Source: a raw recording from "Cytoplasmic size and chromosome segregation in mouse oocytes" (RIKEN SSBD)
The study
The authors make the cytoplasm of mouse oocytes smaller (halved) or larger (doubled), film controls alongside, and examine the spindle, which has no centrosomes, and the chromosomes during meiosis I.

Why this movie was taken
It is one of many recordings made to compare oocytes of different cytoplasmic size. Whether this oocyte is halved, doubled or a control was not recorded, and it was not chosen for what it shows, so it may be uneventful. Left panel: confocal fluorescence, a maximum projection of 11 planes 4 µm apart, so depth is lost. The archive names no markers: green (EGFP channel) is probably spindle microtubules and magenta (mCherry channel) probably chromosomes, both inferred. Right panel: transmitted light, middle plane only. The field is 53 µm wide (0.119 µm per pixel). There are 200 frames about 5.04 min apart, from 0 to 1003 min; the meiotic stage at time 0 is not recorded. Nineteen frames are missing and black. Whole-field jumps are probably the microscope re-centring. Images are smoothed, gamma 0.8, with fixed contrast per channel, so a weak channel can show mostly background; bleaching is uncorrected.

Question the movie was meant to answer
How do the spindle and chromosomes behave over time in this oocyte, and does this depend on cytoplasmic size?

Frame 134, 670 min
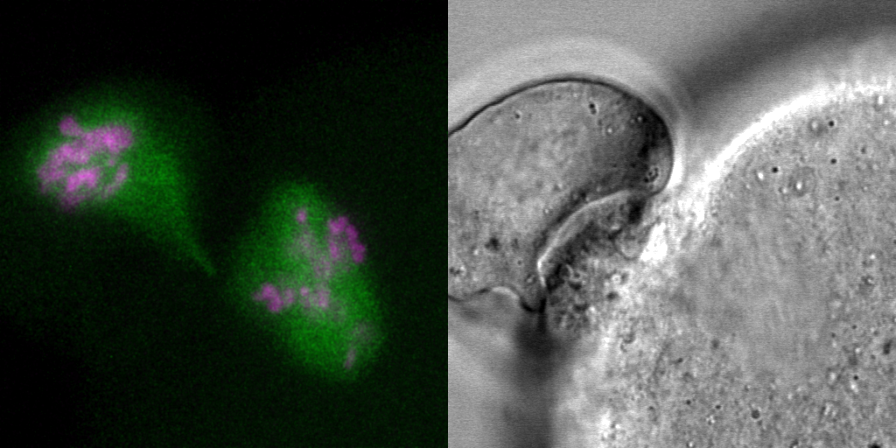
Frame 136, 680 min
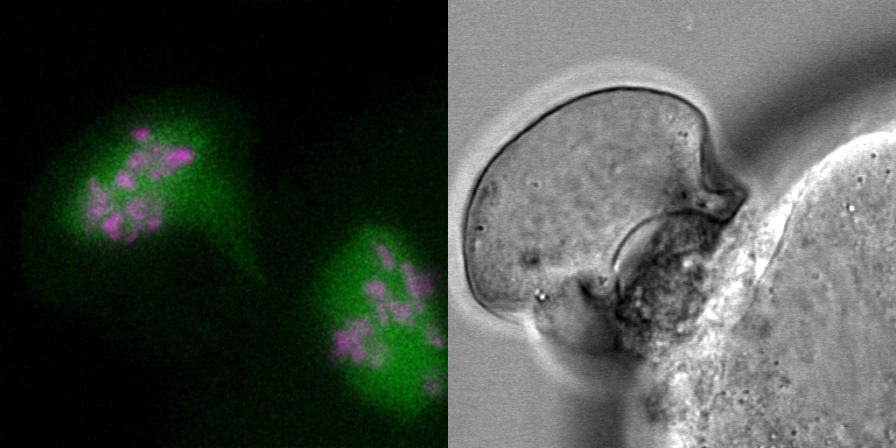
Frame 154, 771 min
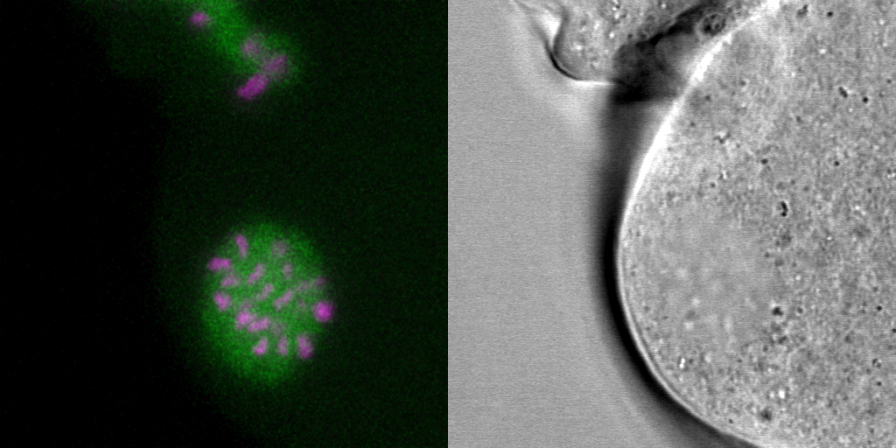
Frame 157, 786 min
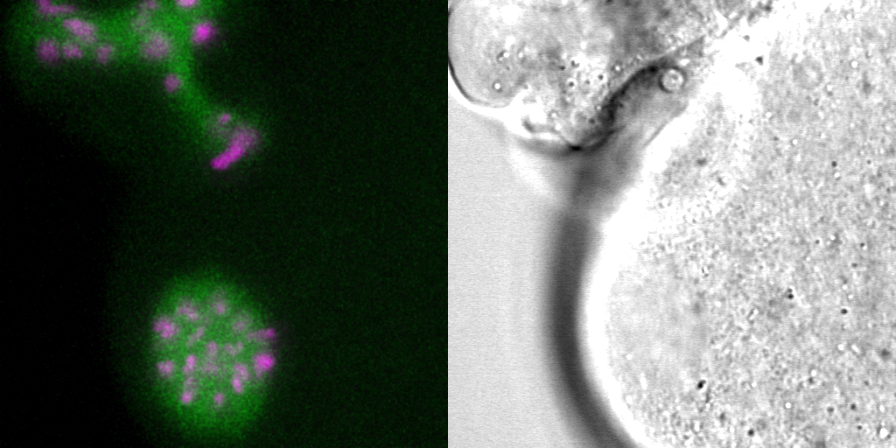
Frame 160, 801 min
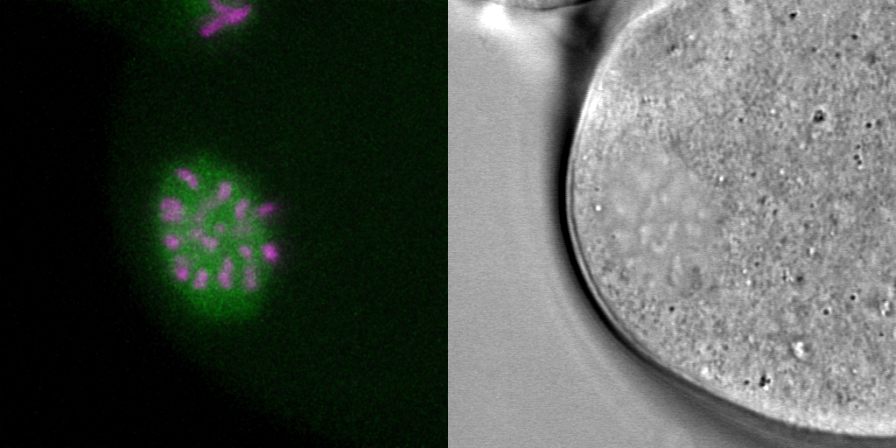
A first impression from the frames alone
Arms of the polar body's branched spindle appear to point into its surface lobes. Seen: at 716 min chromosomes sit in separate clusters, with deep surface folds lying roughly between the upper cluster and the rest. At 741 min the array is three-armed and the lobe is heart-shaped. Two arms project into its two rounded lobes, and the third points to the tapered end by the oocyte. The notes treat folding and array disorder as separate. Known: in mouse oocytes, chromatin near the cortex can induce actin-rich protrusions through Ran-GTP, and spindle midzones can induce furrows. Inference: each cluster may shape the cortex above it, so the polar body may be attempting division without anaphase. The reverse is also possible, with cortical folding splitting the array. The transmitted image is a single plane, so the match could be chance.

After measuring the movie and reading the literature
Polar body dents between its separating chromosome groups
In one mouse oocyte's polar body (the small discarded cell), chromosomes spread into two groups and about 15 minutes later a temporary fold appeared between them, but what caused it is untested and the later match between a three-armed spindle and the surface lobes is no better than chance.

The tests that would show cause, actin or myosin imaging, drugs and true three-dimensional outlines, cannot be run on these projections, and the one test of arms pointing into lobes came out against the claim at the frame the reader relied on.

After the first division both sister cells of this oocyte rebuild a microtubule array. In the oocyte it becomes a bipolar spindle. In the polar body it stretches, scatters its chromosomes and becomes three-armed. This three-armed form was seen in this polar body and in none of three other movies.

Rotating the array inside the traced outline gives an equally good match in 2% of orientations at 716 min but 26% at 741 min. The frames are correlated and from one cell.

The fold itself is real: it appears in the transmitted plane and the projected green haze. Projected chromosome span grew from 7 to 21 µm between 660 and 690 min, with a 2.6 µm gap by 690. The outer edge stayed smooth to 701 min, dented 2.0, 3.3, 4.4 and 5.0 µm at 706-721, then relaxed to about 2 µm. It lay between the upper chromosomes and the rest. This is one event in one polar body. Against a division attempt, chromosome span and gap shrank as the dent deepened. The dent's central position is weak evidence because the measuring window was centred on the array. And because depth is lost, a turning polar body could bring an older fold into profile and the array into the plane, mimicking the order.

The other movies show lobes and arrays coming apart. In 2014_4_2_L11 the new polar body is lobed over a single chromosome plate and later round. In 2013_12_19_L10 it is waisted with chromosomes spread to 30 µm, then rounds up while the array stays a C; there the array hardly fits any other way. In 2013_12_19_L11 it leaves the field. Here too, folds precede arms.

My reading, as inference, is that the array spreads through a misshapen polar body whose shape mostly sets arm direction. Confinement alone does not explain the good match at 716 min. A chromosome-induced transient furrow stays open. The nearest precedent is the one-sided furrow near an anaphase spindle midzone in activated eggs (PMC3179692), with a cortical domain above each chromatid cluster (PMC8448345). What is left as new is a description in a first polar body, without seen anaphase.

The dataset's abstract does not mention it; the paper was not found, and the searches returned no report.

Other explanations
1) Chromosome groups, or microtubules between them, induce a transient furrow, a failed division attempt (about 20%). For: apparent split leads the fold by about 15 min; one-sided, regressing fold; L10 also has a waist with chromosomes spread 12.3 to 29.7 µm (584-626 min). Against: 1 ordered event; grouping collapses as the notch peaks; no anaphase; L10's indentation is already present when spreading begins; no actin or myosin label, no perturbation.
2) Turning of the polar body brings an older fold into profile and tilts the array into the image plane (about 15%). For: depth is lost, the polar body shifts between about 696 and 731 min, and older folds exist. Not tested; it could produce both the apparent order and the spread.
3) Folding splits the array (about 5%). The outer fold appears later than the split, which speaks against it unless rival 2 holds; the inner concavity is not excluded.
4) Focus or chance (about 5% for the 716 min fold; likely for the 741 min lobe match). The fold is in the haze at three thresholds, and transmitted sharpness shows no jump at frames 139-145.
5) Degeneration or fragmentation. Crumpling and debris fit; chromosomes and microtubules remain organised to at least 786 min. Not tested.

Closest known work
Nearest: PMC3179692 (passages read): in activated mouse MII eggs chromatin induces a cortical cap that protrudes, and an anaphase spindle midzone induces a one-sided furrow only in nearby cortex. Same: one-sided fold between two chromosome groups. Differs: egg in anaphase II with labels and drugs. Left as new: only the description of such a fold in a first polar body without seen anaphase, 1 event.
PMC8448345 (passages read): in anaphase II the polarised cortex divides into a domain above each chromatid cluster and attracts chromatin. Differs: egg, real anaphase.
PMC6168559 (passages read): cortical furrowing near a meiosis II anaphase spindle depends on distance. Oocyte only.
PMC7125192 (passages read): soft oocytes deform and misalign chromosomes; the authors suggest a biochemical link. Oocyte, not polar body.
PMC7253481 (passages read): EGFP-Map4/H2B-mCherry imaging in oocytes from the Kitajima laboratory; the passages returned do not treat polar body arrays.
PMC7760350 (abstract only, not opened): ascidian polar body tethering; not the same.
Searches on first polar body spindle, fate, fragmentation and division returned no report of this; open papers only, searches exhausted.

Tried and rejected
Arms into lobes at 741 min: not better than rotations. Focus change as sole cause of the fold: unlikely, the haze shows it. Order in L10: not resolvable, frames 113, 116 and 120 are missing and the indentation is already present. Skeleton tips in L10: too noisy. Notch values at frames 149-150: discarded, a third measurable. Not run: null for notch position, three-dimensional tracking of polar body rotation (projection only), actin imaging or perturbation (not in the data).

